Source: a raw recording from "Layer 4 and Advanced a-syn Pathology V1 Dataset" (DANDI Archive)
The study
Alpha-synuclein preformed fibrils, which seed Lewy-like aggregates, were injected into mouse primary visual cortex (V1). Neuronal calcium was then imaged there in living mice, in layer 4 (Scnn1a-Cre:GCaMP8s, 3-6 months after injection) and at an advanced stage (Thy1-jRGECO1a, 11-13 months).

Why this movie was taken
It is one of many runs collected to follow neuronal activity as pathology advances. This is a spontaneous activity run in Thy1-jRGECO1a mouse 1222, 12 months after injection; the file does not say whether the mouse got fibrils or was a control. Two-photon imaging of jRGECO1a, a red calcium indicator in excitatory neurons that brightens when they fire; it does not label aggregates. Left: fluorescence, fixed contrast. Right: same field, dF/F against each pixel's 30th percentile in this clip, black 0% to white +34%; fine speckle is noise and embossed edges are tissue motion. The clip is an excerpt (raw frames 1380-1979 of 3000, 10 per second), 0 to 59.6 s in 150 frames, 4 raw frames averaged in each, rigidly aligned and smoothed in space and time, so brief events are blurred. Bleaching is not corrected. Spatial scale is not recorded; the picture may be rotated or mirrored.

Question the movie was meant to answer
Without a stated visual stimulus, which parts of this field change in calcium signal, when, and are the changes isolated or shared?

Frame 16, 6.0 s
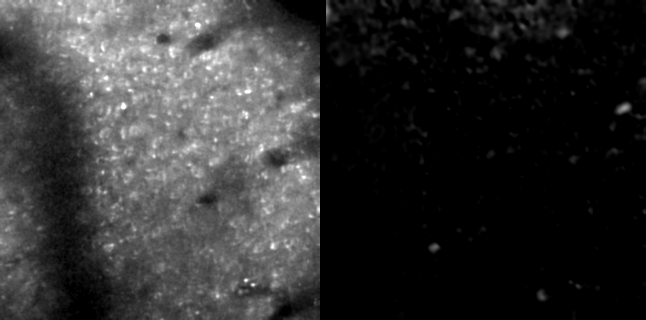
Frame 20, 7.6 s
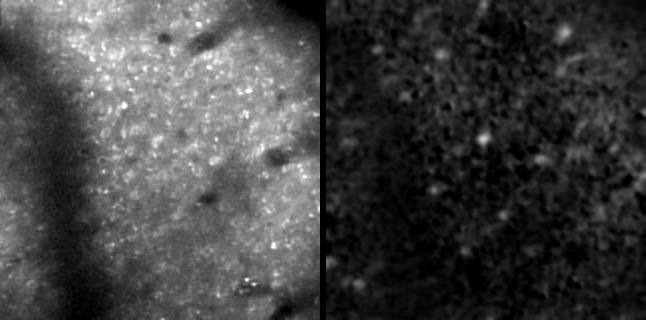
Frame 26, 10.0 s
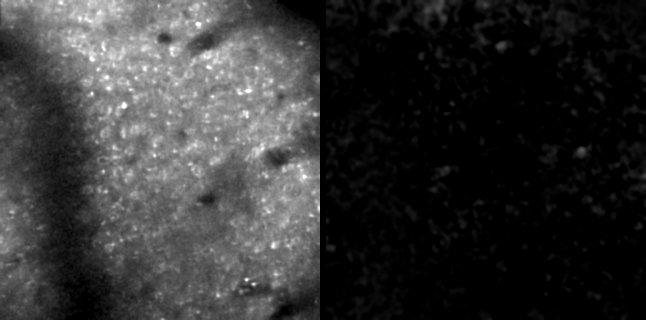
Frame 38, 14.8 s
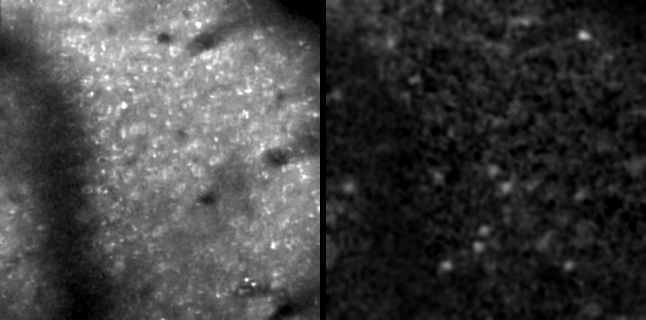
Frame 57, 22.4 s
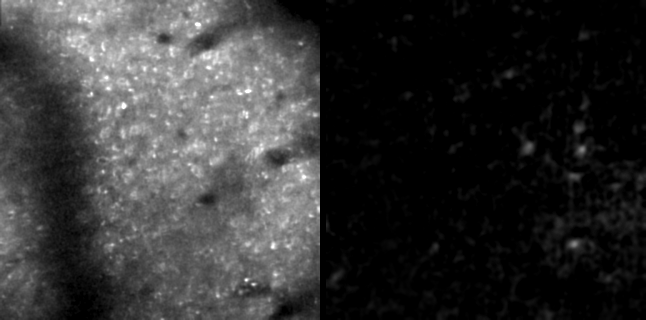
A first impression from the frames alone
Much the same group of neurons appears active at 1.6-3.2 s and again at 30.4-31.6 s, with similar leaders. Frames: the mid-field neuron and the one beyond the gap are bright at 1.6 s. By 3.2 s the one beyond the gap is still raised, and the neighbour and a site nearer the elongated gap are up. At 30.4 s the same first two lead, and by 30.8-31.6 s the other two positions are raised as well, weakly for the neighbour. The elongated-gap neuron is active around both periods, but after the others at 4.8 s and before them from 27.2 s. The notes recorded a return only for the neuron beyond the gap. Established: cortical ensembles can recur spontaneously. Inference: this may be a reactivated ensemble with a partly preserved order. Two episodes matched by eye, from many active sites, could coincide by chance, and the neighbour also fires outside the group.

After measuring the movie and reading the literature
A small group of neurons fires together twice
In one minute of unstimulated activity in one mouse's visual cortex, six active spots, at least four of them clearly the same cells, lit up together at about 2-4 s and again at about 31 s; whether this exceeds chance depends on how activity is counted, and no fixed firing order could be shown.

Two requirements failed before anything else: the recurrence is not significant once the choice of this pair of windows is counted (p 0.06-0.89 across four thresholds), and the order test is negative (p 0.12 by half-rise, 0.43 by peak). Full-length, unaveraged data, which could settle both, are not available here.

What is seen is this. In one minute without a stated stimulus, 6 of 125 active sites in this patch of visual cortex brightened at 1.2-3.6 s and again at 30.4-32.4 s. Four are clearly the same cells, with matching footprints and centres within a pixel; the mid-field cell is probably the same, and the 'neighbour' is mixed with an adjacent cell. The reader's four named places are confirmed as active; two members were missed. All six join these 2 windows and no more than two join any of 7 other burst windows, but they were chosen for that. Motion and focus are poor explanations.

Is it more than chance? Of the cells active in the first burst, chosen without reference to the second, 6 of 15 returned, against 12 of 110 others (10% threshold). That survives correction over later windows at 10% and 12% (p 0.041, 0.001), but not at 8% or z>4. An activity-weighted null agrees at one threshold of four. I put real recurrence at 60% and chance at about 35%. Most members do not return.

The order is unresolved. The first burst spans 1.7 s, the second 0.32 s, within one averaged frame. The two named leaders rise with two unnamed cells.

A stronger recurrence turned up post hoc: frames 11-17 and 67-73 share 8 of 17 and 14 active cells, familywise p 0.002-0.003 at three thresholds and 0.073 at the fourth, peak-order rho 0.91, weaker in burst-centred windows (0.054). It follows the reader's group the first time and precedes it the second, so one replayed sequence does not fit. Separate groups reactivating is an inference.

In 0 of 3 other spontaneous movies was a pair significant; planted groups of six to eight were usually found, but four were missed in the same-mouse movie. The nearest paper opened, PMC8376248, already establishes recurring spontaneous ensembles in mouse visual cortex. The record does not report this set, and no dataset paper was found. Cause, behaviour and injection status are untested.

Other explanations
1. Chance overlap of active cells, picked by eye: about 35%. For: all the negative tests listed above. Against: the held-out result at 10-12% thresholds, and five of the six fire little elsewhere.
2. Arousal, movement or another shared input recruiting excitable cells: a possible cause of true recurrence and not exclusive of it; cannot be tested without behaviour or pupil data. For: frame 78 is the largest burst with raised background. Against a simple version: bursts at 11-16, 57-63 and 88-94 recruit 1, 1 and 0 of the six.
3. Focus or tissue motion: about 5%. No z control exists. Against: small shifts, stable structure, mostly positive pixel changes.
4. Different adjacent cells taken as one: excluded for 4 of 6 sites, possible in part for A and C.
5. Processing: averaging four frames and 1-2-1 smoothing can merge separate firings into apparent coactivity over about 1 s and erase order, but cannot make distinct cell-shaped transients 29 s apart. The excerpt is 600 of 3000 raw frames, so how often the set recurs is unknown. A single optical plane can mix cells above or below; this may affect A and C.

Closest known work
Nearest: PMC8376248 (opened by passages), Long-term stability of cortical ensembles. Same: spontaneous ensembles in mouse visual cortex by two-photon imaging, coactivity tested against circular shifts, Jaccard similarity, recurrence beyond shuffled data. Differs: transgenic GCaMP6 mice without fibrils, layer 2/3, multi-day recordings, many repeats. Left as new: only one more instance, in jRGECO1a cortex 12 months into a fibril study.
PMC8643497 (opened by passages): fibril model, awake two-photon imaging at 10 Hz; differs in somatosensory cortex and striatal injection, with correlations raised only during whisking and unchanged in stationary epochs; no recurring set in the passages read.
PMC3689151 (abstract opening only): repeated spike sequences, hippocampal CA3 ex vivo.
PMC6181368 (abstract opening only): Thy1-jRGECO1a mice; the indicator line, not this result.

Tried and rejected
Preserved order and fixed leaders: not supported. Following the cells in the mouse's other movies: fields differ (first attempt failed on a function argument). Circular shift as sole test: too lenient. Fixed-bin scan: top pair was frames 11/67 (familywise p 0.003), not the reader's. Burst-centred windows weakened even that pair (p 0.054), and at the 12% threshold its familywise p is 0.073.

